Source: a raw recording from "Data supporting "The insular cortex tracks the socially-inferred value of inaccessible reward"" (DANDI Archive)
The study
The authors image neurons in the anterior insular cortex of male mice that learned that a cue predicts a chocolate milkshake. On separate days the cue is given with the reward out of reach while three, one or no other mice can get it; innocuous and painful stimuli follow. They ask how the insula represents a reward only others can reach, and whether exclusion changes responses to pain.

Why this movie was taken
It is one of many sessions, collected to compare conditions, and was not chosen for its content. It is a tone-only control: the cue plays but no mouse can reach the milkshake. Awake wild-type C57BL/6J male Cage20-M4, lowest rank in its cage; GCaMP7f (brighter when neurons are active), head-mounted one-photon miniscope through a GRIN lens. Left: fluorescence. Right: dF/F of the same field against each pixel's 25th percentile in this clip, so values are relative. The clip covers about 60 s from 16.3 min into a 56 min recording; 5 raw frames averaged per frame, about 0.33 s apart. Cue times and scale are not given. Stored motion-corrected and apparently spatially filtered; dark halos may be artefacts.

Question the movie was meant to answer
Which parts of the field change in fluorescence during this stretch of the control session, when, and do they change together or separately?

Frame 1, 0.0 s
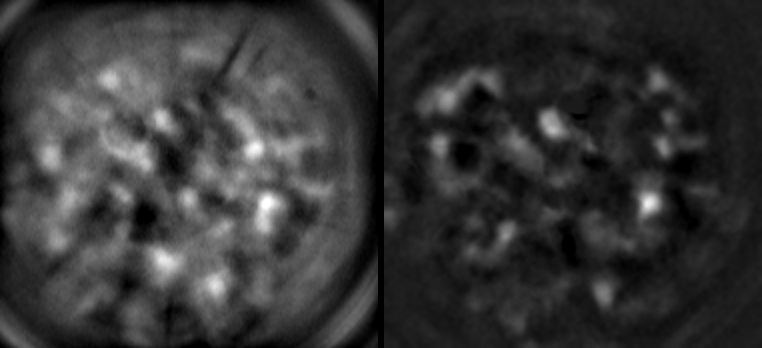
The anterior insula is a cortical area that combines taste, body-state and social signals. Here its neurons are viewed through a GRIN lens in an awake mouse. When a neuron fires, calcium enters through voltage-gated channels and binds GCaMP7f, which brightens within a fraction of a second and, by its own kinetics, should fade over roughly a second or less after spiking stops. Each signal therefore reports recent firing, smoothed in time, and one-photon light also mixes in neuropil and out-of-focus cells. The thin dark streaks are probably blood vessels absorbing light. The session asks how this network behaves when a learned reward cue plays but no mouse can get the milkshake.

The network is already active, in a patchy way. One compact, soma-like lateral source, about halfway between the centre and the lens edge, stands highest above its own baseline, a second near the centre is also raised, and weaker sources are scattered between them and on the opposite side, where some merge into an arc. Other cells that are bright in raw fluorescence barely stand out in dF/F, so their brightness probably reflects high resting signal or indicator level rather than a current transient. A single frame cannot show whether the raised cells are rising or decaying, whether they fire together, or whether a cue has just played.

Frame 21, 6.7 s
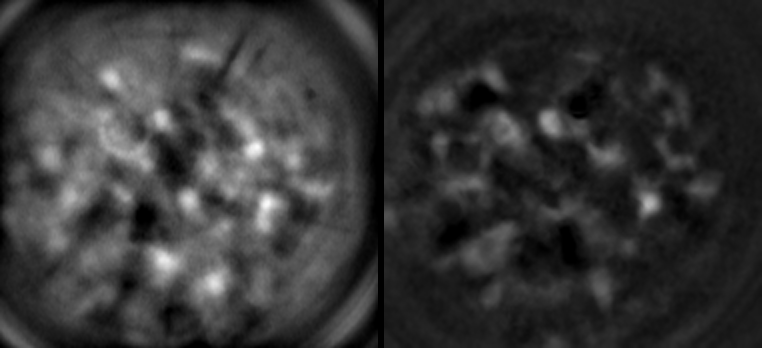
The insular cells change their activity separately, over seconds, rather than in one shared burst. The strongest lateral source fades smoothly from the first frame, losing about a quarter of its dF/F by 6.7 s, while the central one first rises slightly to about 1.3 s and then slips. The arc, the source at the bottom and several weak lateral sites fade at a similar slow pace. GCaMP7f itself clears far faster: in cerebellar boutons its fluorescence decays in about 0.13 s after ten spikes [PMC12045362]. Falling firing could stretch the fade, but so many cells fading alike could also share slow calcium clearance or out-of-focus light, so a raised signal is weak evidence that a cell is still firing.

Meanwhile other sites take over in turn. A patch beside the central source strengthens from the start to about 3.3 s, and a small source on the arc's side of the field gives way to a broad patch by 2.3-4.7 s. A band nearby rises from about 4 s, and a new source beside the centre appears at 5.7-6.7 s. The patches probably pool several cells, neuropil or out-of-focus light. Dark pits deepen beside some rising sources, as spatial filtering would produce. No field-wide rise marks a cue, although that filtering would hide much of one.

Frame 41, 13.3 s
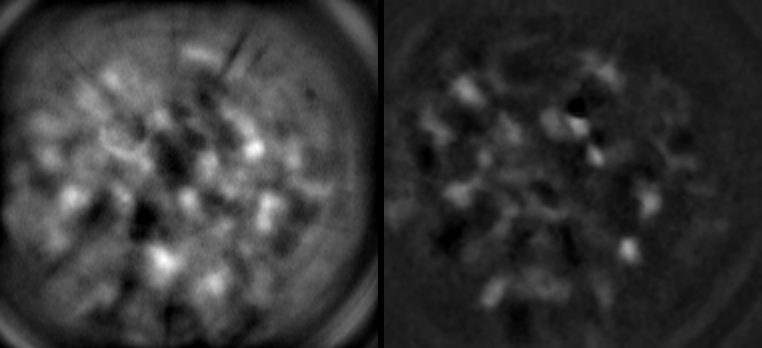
Insular activity keeps passing between small groups of neurons, and this time two neighbouring sources rise nearly together. Right beside the fading central source, one compact source brightens by 7.7 s; another, a short distance away, sharpens out of a diffuse patch. Both peak near 9 s, within two seconds of rising, and then decline slowly but remain raised at 13.3 s. This fast rise and slow fall resembles the earlier lateral source, so one burst with a long tail would fit as well as continued firing. Shared input could pair them; the dark pit alongside deepens as they brighten, probably through spatial filtering.

Other cells follow their own timing. A source near the lower edge peaks around 9 s, while one below the strong lateral source climbs from about 8.7 s to a peak near 10.7 s and then declines slowly. The broad patch present at 6.7 s keeps fading, losing about a third of its signal by 9 s. From 11 to 12.3 s three separated sites brighten, one on the margin of a former dark pit. Their near-coincidence could reflect common input, or simply chance among many independently active cells; the field as a whole still does not rise together.

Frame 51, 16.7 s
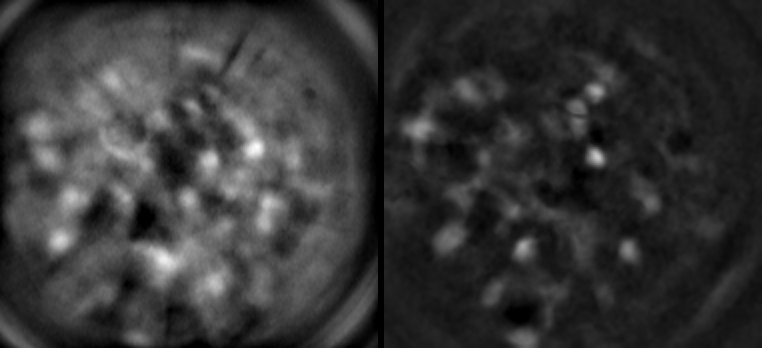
Several separated groups of insular neurons now increase their activity within about two seconds, the nearest thing to a coordinated rise so far, though still not field-wide. An already raised compact source near the centre leads, jumping by 15.0 s and peaking around 15.7-16.0 s. Two sources in the lower part of the field emerge from about 15.0 s and are still climbing at 16.7 s. A site on the arc's side near the lens edge builds over the same period, and one above the centre follows from about 15.3 s, with another at the bottom edge. The staggered order could reflect loosely shared input, but with this many independently active cells such overlaps also arise by chance, so neither a cue nor an arousal change need be invoked.

Meanwhile other cells fade, including the strong lower source opposite, which loses about a quarter of its dF/F, arguing against a general brightness change. One of the new sources occupies a former dark pit, so some pits may mark quiet cells. The pit above the centre fills by 15.7 s, leaving a thin seam, while the bottom one deepens; the tissue barely shifts, so local firing and spatial filtering are more likely causes than movement.

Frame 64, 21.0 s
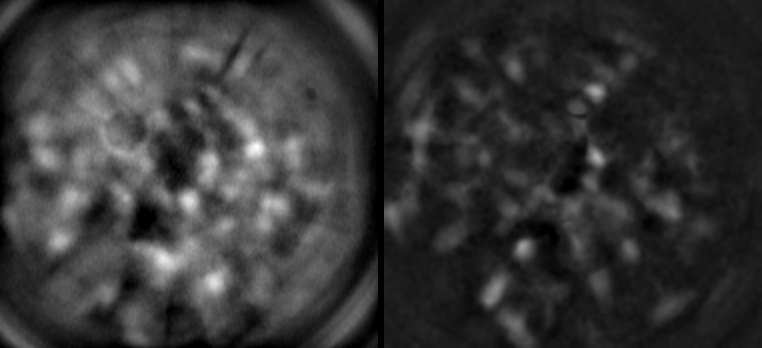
The neurons recruited in the last interval now wind down on separate schedules while others take over. The leading source beside the centre declines slowly from 16.7 s, and the arc-side lower source fades from about 17.3 s. Its counterpart across the lower field keeps climbing to about 18 s before declining, and the source above the centre peaks near 17.3 s. A small source inside the arc brightens briefly, peaking at 18 s. An elongated source in the lower field rises later, from 17.3 s to a peak near 19.3 s, and slips only slightly. These offsets show cells changing individually rather than in one synchronous burst.

From 18.7 to 20.3 s recruitment becomes broader: about ten mostly weak sites brighten across the field, among them a lateral source opposite the arc, one just below the central source, one low in the centre and others toward both edges. The tissue shows no matching lateral shift, and some sites keep strengthening to 21.0 s, so new firing is more likely than movement, although a slight focus change could still contribute. Dark pits beside the central and lower sources deepen in the same step. The older compact sources continue declining through it, so this is recruitment of additional cells rather than a network-wide burst.

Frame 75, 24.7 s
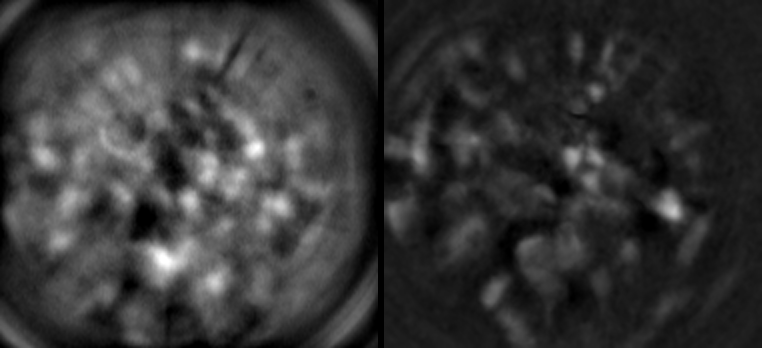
Insular activity passes from slow local handovers to another cluster of near-coincident rises, again in separated groups rather than field-wide. Until about 23.3 s changes stay mostly local: a patch just inside the arc builds by 22.3-23 s and holds, and the compact lower source loses its peak while a broad patch emerges beside it. The patch keeps expanding to 24.7 s, and since raw fluorescence there also brightens, it probably pools several newly active cells and neuropil rather than one soma.

Between 23.3 and 24.7 s, the lateral source opposite the arc, already raised, climbs steeply, a cluster beside the centre gains members, and the arc's edge brightens. Common input could produce this timing, but overlaps of this size also arise by chance among independently active cells, so it does not mark a cue. Not all cells join: the elongated lower source slips slightly. Dark gaps deepen beside the lateral source as it brightens, as spatial filtering would produce, and a streak appears near the lens edge; a very small tissue shift accompanies the step. The central pit largely filled at 21.7 s and then partly returned, which makes it a poor guide to neuronal silence.

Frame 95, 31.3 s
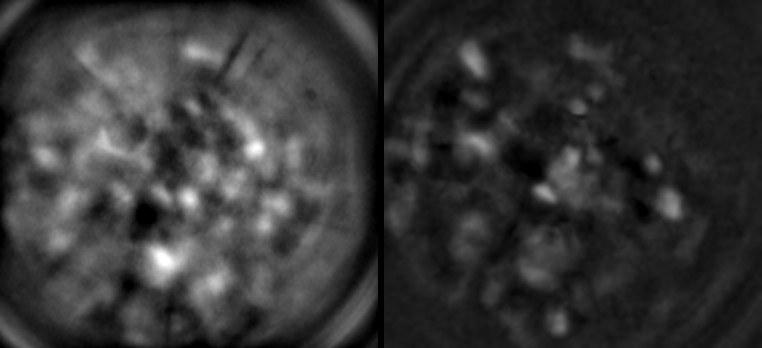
The insular neurons that rose together now uncouple, and activity passes to their neighbours in sequence, again without a field-wide rise. The central cluster peaks near 25.7 s and then loses its members on the lateral-source side, while the lateral source and elongated lower source fade. Two compact neighbours take over about a second apart: the one above the cluster rises from 25.7 s and peaks by 26.7 s, and the one beside it climbs from 26.7 to about 28.3 s. The upper one fades by 29 s, while the other is still well raised at 31.3 s, so each follows its own time course.

A source inside the arc strengthens until about 29-30 s, and a small one near the lateral source emerges by 28 s. Two more begin late: one at the bottom edge from about 29.5 s, and an elongated one near the lens edge, mainly from 30 s, perhaps a soma with a process, since raw fluorescence brightens there too.

From 29 s a patch fills a dark raw-image pit beside the cluster. Low baseline exaggerates its dF/F, and the adjacent gap deepens, probably through spatial filtering, since the tissue barely shifts.

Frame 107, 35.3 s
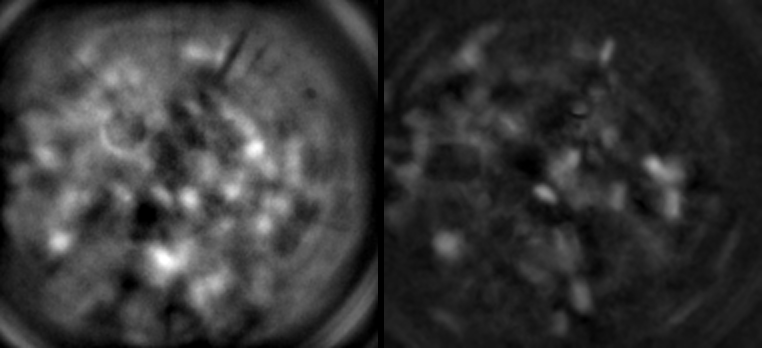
Insular activity keeps moving to near neighbours, each rising on its own schedule. The lateral source declines from 31.3 s while the small source beside it strengthens and gains a second neighbour by 34.0 s, leaving the pair the strongest signal nearby at 35.3 s. The bottom-edge source fades as an elongated one just above it rises at about 32.7 s and holds. Across the lower field, a diffuse patch fades and a compact source emerges nearby from about 32 s; raw fluorescence brightens there too, supporting real firing. A narrow source also appears on the lateral side of the fading central patch around 34.0 s. Local excitation may link these neighbours, but unrelated inputs could look the same.

The compact source beside that patch stays raised, weakening slowly; this matches the long tails of other cells, so it does not by itself show continued firing. In the last half second several arc-side sites and one between the centre and the lateral pair begin to brighten.

The elongated lens-edge signal holds until 34.0 s, then fades and changes orientation, weakening the soma-with-process reading. From 34.7 s a thin streak lights up beside the vessel. The tissue as a whole does not shift, so a local vessel or focus change is the likelier cause there.

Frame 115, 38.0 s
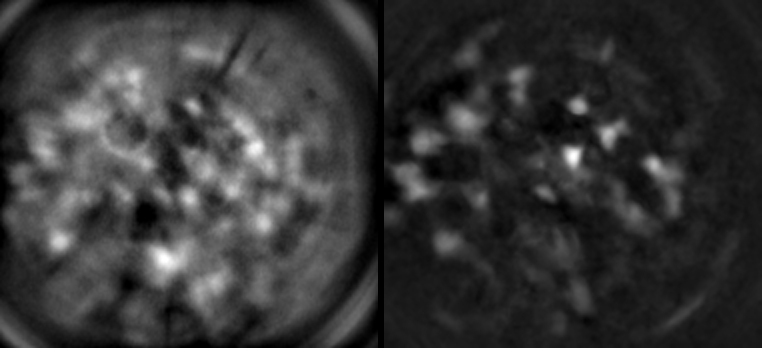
Insular neurons enter a third cluster of rises, again spread over separated groups and not the whole field. Several sources on the arc's side and one between the centre and the lateral pair climb first and are clearly brighter by 36.3 s. Two compact central sources follow from about 36.7-37.0 s and climb steeply, the lower becoming the strongest signal at 38.0 s. The arc-side and central groups are therefore offset by one to two seconds. Shared input recruiting cells at different latencies could explain this, but overlaps of this size are also expected by chance among independently active cells, so the movie does not point to a cue.

Other cells do not join: the elongated lower source and the compact source below the centre fade, while the lateral pair roughly holds. Raw fluorescence also brightens at the upper central source and the arc-side groups, supporting real firing. The upper source replaces the thin seam in the earlier pit, so that pit probably contains a cell, though low baseline inflates its dF/F. The diffuse central patch gives way to one compact source, as if a single soma now dominates. Gaps deepen beside the rising cells, probably through spatial filtering.

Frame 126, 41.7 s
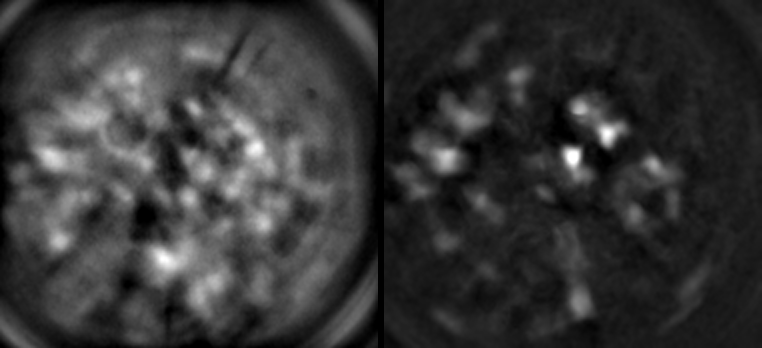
The third rise now splits into slow decay in the strongest central insular cell, lasting signal in its neighbour and turnover among the arc-side cells. The lower central source peaks near 39.3 s at roughly twice its baseline fluorescence and then slips by only about a tenth to 41.7 s; its steady look in dF/F is the display ceiling. This outlasts GCaMP7f's own kinetics, so continued spiking is possible, but other cells here also fade over many seconds. A small neighbour touching it appears by 38.7 s and persists. The third compact source in the cluster strengthens by 39.3 s and holds a real plateau, and a weaker patch fills the gap between it and the upper source from about 39.7 s.

On the arc's side, the earlier groups and the lower compact source fade, as does the weaker member of the lateral pair opposite, while the other holds. Between the arc-side groups, a dark pit starts filling around 39.3-40.0 s and becomes a compact source by 41.7 s. Raw fluorescence brightens there too, so a previously quiet cell was probably recruited, although low baseline exaggerates its dF/F. Separately, the lower end of the elongated bottom source rises again from 40.3 s. These different onsets and durations show cells leaving the shared rise individually.

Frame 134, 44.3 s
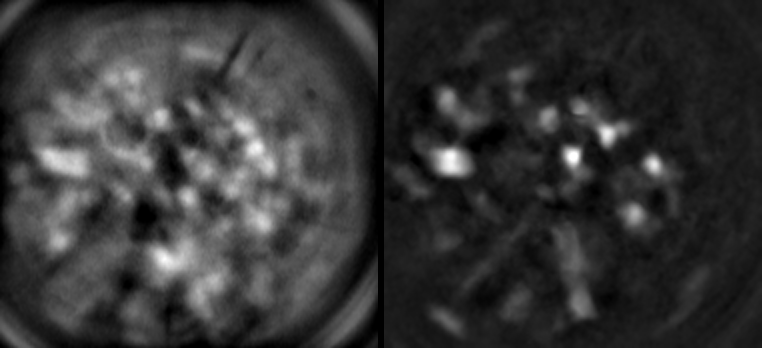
Arc-side insular cells now take over as the main rising group, while the central cells slowly wane. The compact source between the earlier arc groups, probably the recently recruited one, climbs steeply from 41.7 to 43.0 s and more slowly after that. It widens toward the centre, where raw fluorescence also brightens, so a neighbouring cell or neuropil has probably joined. A source higher on the arc sharpens by 44.0 s.

The lower central neuron is still far above its baseline but continues its slow decline, and the upper and third central sources fade too. Beside the upper one, on the arc's side, a new compact source appears at 42.7 s and strengthens, with matching raw brightening. Opposite, two separate lateral sources rise, one from about 42.7 s and the other mainly by 44.0 s, as a weaker neighbour fades.

These onsets are spread over more than a second while weaker arc-side patches decline, so shared input is possible but not required. The gap beside the arc source deepens as that source brightens, as spatial filtering would produce. A straight oblique streak emerges around 43.3 s without any measurable shift of the tissue, so a local vessel or focus change is likelier there than movement.

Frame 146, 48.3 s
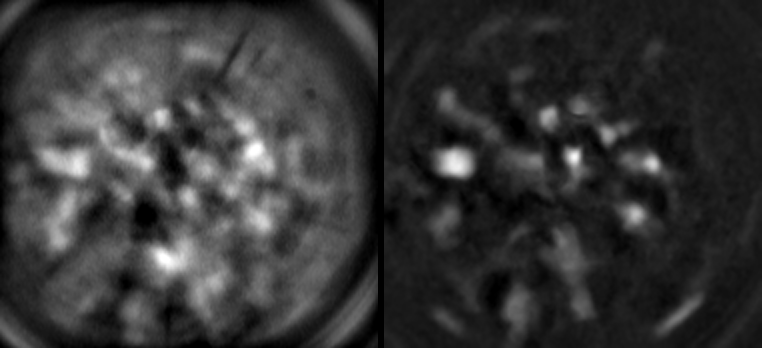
The strongest insular neurons now pass their peaks while weaker activity builds around them, so slow decline and local recruitment overlap. The arc-side source peaks near 45.7 s and then eases slightly, while the lower central neuron loses about a sixth of its signal. Both remain far above baseline. They decline more slowly than most cells here, so some continued spiking is plausible, but the movie shows no plateau in the central one. In the space between them, a diffuse patch builds from about 45 s. By 47.0 s a faint band extends from the higher arc source toward it, with raw fluorescence brightening along the same curved path. This could be several cells and their neuropil becoming active together, but a single spreading process could look similar.

Elsewhere, timing remains individual: the third central source fades, its compact neighbour on the arc's side strengthens by 47.0 s, and the upper lateral source weakens slightly and widens inward. A lower arc-side patch rises only from 47.7 s, with matching raw brightening. A bottom patch grows from about 46 s while the gap beside it deepens, and the lens-edge streak strengthens, perhaps from a local optical change rather than firing. The oblique streak largely fades.

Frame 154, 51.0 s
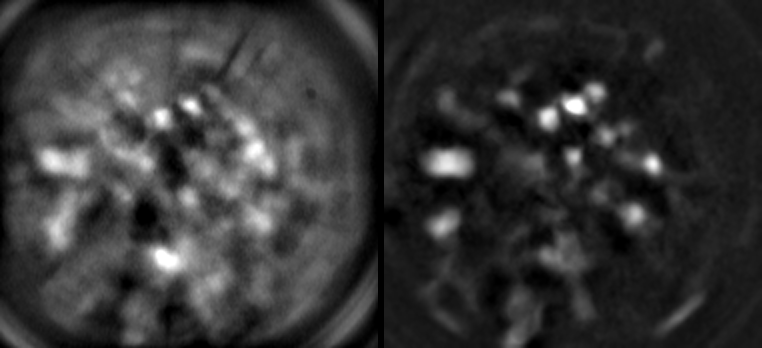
Activity in the insula shifts from the waning lower central neuron to a compact group just above it. The upper central source, which had faded earlier, probably reactivates: it climbs steeply from 48.7 s and becomes the strongest signal by 50.7 s, with clear raw brightening. A neighbour on its far side emerges at 49.3 s, its arc-side neighbour strengthens mainly from 50.0 s, and a weaker source farther toward the arc appears at about the same time. This sequence of neighbouring cells could reflect shared input or local excitation, but the movie cannot separate them.

Meanwhile, the lower central neuron keeps fading and the diffuse patch and curved band weaken. The band's brief life does not establish a connecting process. The arc-side source stays high but widens toward the lens edge, so another cell has probably joined, while the patch below strengthens into a more compact source. A compact lower source that is among the brightest in raw fluorescence also begins to rise, so a high resting signal does not mean a silent or unhealthy cell. One lateral cell brightens moderately and others largely hold, which argues against a field-wide burst, though a slight focus change could sharpen compact sources while diffuse ones fade.

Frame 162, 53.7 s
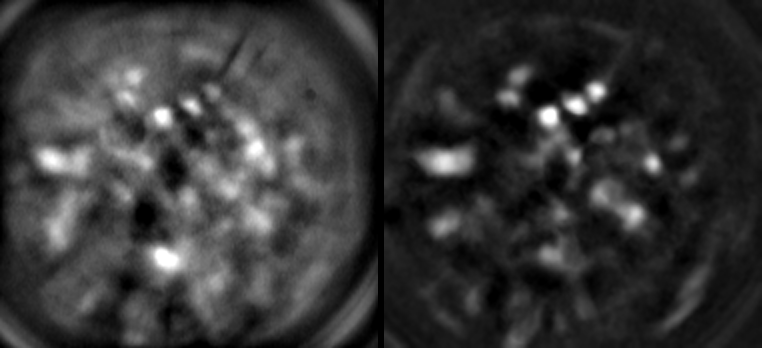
The compact group above the lower central neuron now stays active by trading its lead between members. The reactivated upper central neuron declines from about 51.3 s, while its arc-side neighbour strengthens to about 52.5 s and then holds as the brightest of the three; the far-side neighbour climbs until about 53.3 s. Their different trends argue against a general brightness change and suggest that each cell was driven at its own time.

Between 52.3 and 53.7 s recruitment is the widest of the clip so far, with more than ten mostly weak sites brightening in separate places. Farther toward the arc, a companion beside the weaker source climbs mainly from 52.3 s, with raw brightening. In the lower lateral region, a source next to an already active one rises by 52.0 s and broadens by 53.7 s, probably as another cell or neuropil joins, and the raw-bright lower source keeps rising. Meanwhile the lower arc-side patch, the main arc-side source and the third central source fade, so this is not field-wide, and independent timing alone could produce such an overlap.

From 53.0 s a branched patch appears below the cluster as the adjacent pit deepens. The tissue jumps slightly at that moment, by a small fraction of a cell's width, so a contribution from movement remains possible alongside neuropil or cell activity.

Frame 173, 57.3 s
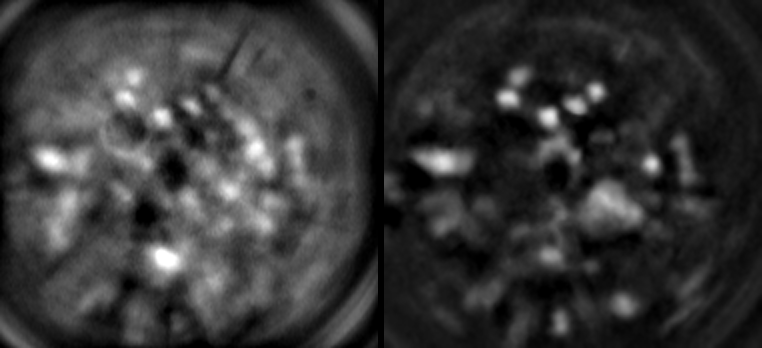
The compact central group now winds down as activity spreads into broader lateral patches. Its three neurons decline together but gradually and remain bright at 57.3 s; this slow fall matches that of most cells here, so it could be the tail of the earlier activation as well as firing at a falling rate. Farther toward the arc, the lower cell of the pair instead strengthens, mainly from 55.5 s, with raw brightening, which argues against a general dimming. The raw-bright lower source also reaches its highest level, about 40% above baseline, near 55 s, so this cell is active despite its high resting fluorescence.

In the lower lateral region, the gap between two active sources fills by 55.0 s. From 56.7 s the signal spreads toward the centre while the outer source fades, so different cells and neuropil probably take over within this patch. Two sources near the lateral edge merge into an elongated band from 56.0 to 57.3 s, with matching raw brightening; neighbouring cells or a process could produce it. A separate compact source also emerges in the lower lateral field from 56.0 s.

The branched patch persists as the lens-edge streak fades, making brief shared movement a less likely explanation, although a lasting focus shift remains possible. The main arc-side source is still raised but fades and narrows.

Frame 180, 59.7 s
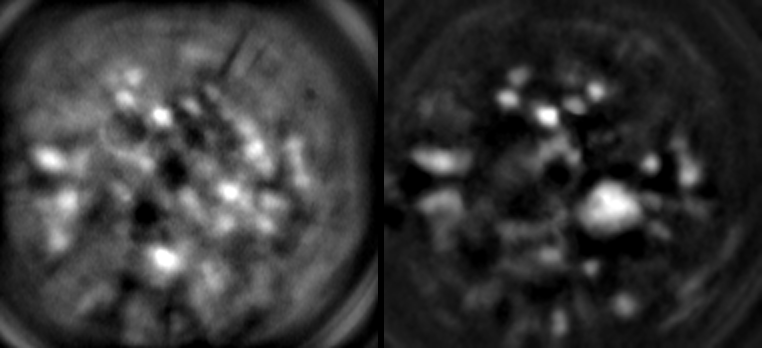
As the clip ends, a few separated insular cells rise while their neighbours fade. The lower lateral patch climbs most steeply between 58.0 and 59.0 s and becomes the strongest signal. Raw fluorescence concentrates in a compact spot inside it, so at least one neuron probably drives the rise, with neuropil or out-of-focus light broadening it.

By 58.7 s the arc-side member of the central trio also brightens again, ending its decline, while its upper central neighbour keeps fading. The lateral band dims at its upper end and brightens at its lower end, favouring separate cells over a single process. Below the main arc-side source, a diffuse patch sharpens and brightens by 59.0 s, with raw brightening too, and small sources low in the centre rise slightly.

The main arc-side source, the pair near it and the compact lateral source weaken, so this is not a field-wide response. Fewer sites rise here than in the wider recruitment a few seconds earlier, no more than independent timing would give, so these onsets do not point to a shared cue or arousal change. Gaps deepen around the rising cells, probably partly from spatial filtering.

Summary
Anterior insular neurons show shifting combinations of active cells. Spiking lets calcium in, and GCaMP7f reports it as a smoothed trace of recent firing, mixed here with neuropil and out-of-focus light. Over this minute, activity moved between small groups without a visible field-wide burst. Two sources led at 0 s and faded slowly, and neighbours took over until about 13 s. Clusters of rises in separated groups came near 15-16, 19-20, 23-25, 35-38 and 52-54 s, each leaving other cells flat or fading. None gathered more cells than independent timing would give by chance, so shared drive is possible but not shown.

Most cells rose within about two seconds and took 4-10 s to fall by half, so new onsets time activity better than signals that stay raised. The lower central neuron peaked near 39 s at about twice its baseline and then declined steadily, reaching half near 51 s. An arc-side source peaked near 46 s and still kept half its signal at the end. The upper central group took over around 50 s, trading its lead between members, before a broad lateral patch dominated at 59 s. Inhibition, shared input and arousal could all shape such turnover, but the movie does not separate them. Mixed responses are expected: in mouse agranular insula, separate cells raise or lower their activity during social exploration [PMC7529241].

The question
The movie answers this partly. It shows clearly that changes occur at many separated sites, mostly in turn: the arc and lateral sources at 0 s, weak scattered sources at 21.0 s, central and arc-side cells at 38.0 s, the arc-side and lower central sources at 48.3 s, and the lateral patch at 59.7 s. Some sites rise within about two seconds of each other, but no more often than chance, and they soon diverge. No frame shows the whole field rising, although the stored movie's spatial filtering, which surrounds bright cells with dark margins, would hide much of such a change. Tissue drift is tiny, so movement explains little, but focus changes remain possible and patches may pool several cells. Without cue times, tone responses cannot be identified, nor can exclusion or pain effects.

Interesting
1. A central site active at 0 s is weak at 21.0 and 38.0 s, and a source at nearly the same place is active at 48.3 and 59.7 s. The later source sits about a third of its width from the first, far more than the tissue drifts, so two overlapping neighbours are more likely than one re-recruited cell. I am moderately confident. Source extraction across the whole session, aligned to cues and behaviour, would test this.

2. Signals last many seconds, far beyond GCaMP7f decay, and most cells share this slow fall; the same appears in this mouse on another day and in a second mouse. That favours a common cause, such as slow calcium clearance, out-of-focus light or processing, though firing that tapers in each cell is not excluded. The lower central and arc-side sources fall more slowly still and are the best candidates for lasting firing. Deconvolution, two-photon imaging or electrophysiology would help.

3. A compact source on the lateral side of the centre is among the brightest in raw fluorescence throughout, yet its dF/F never exceeds about 9%. It could be a tonically active neuron, or one with high indicator level or poor health. Another equally bright one, low in the field, rose by about 40% near 55 s, so high resting brightness alone does not mean a flat cell. Silencing activity, or imaging at a calcium-independent wavelength, could separate the explanations.

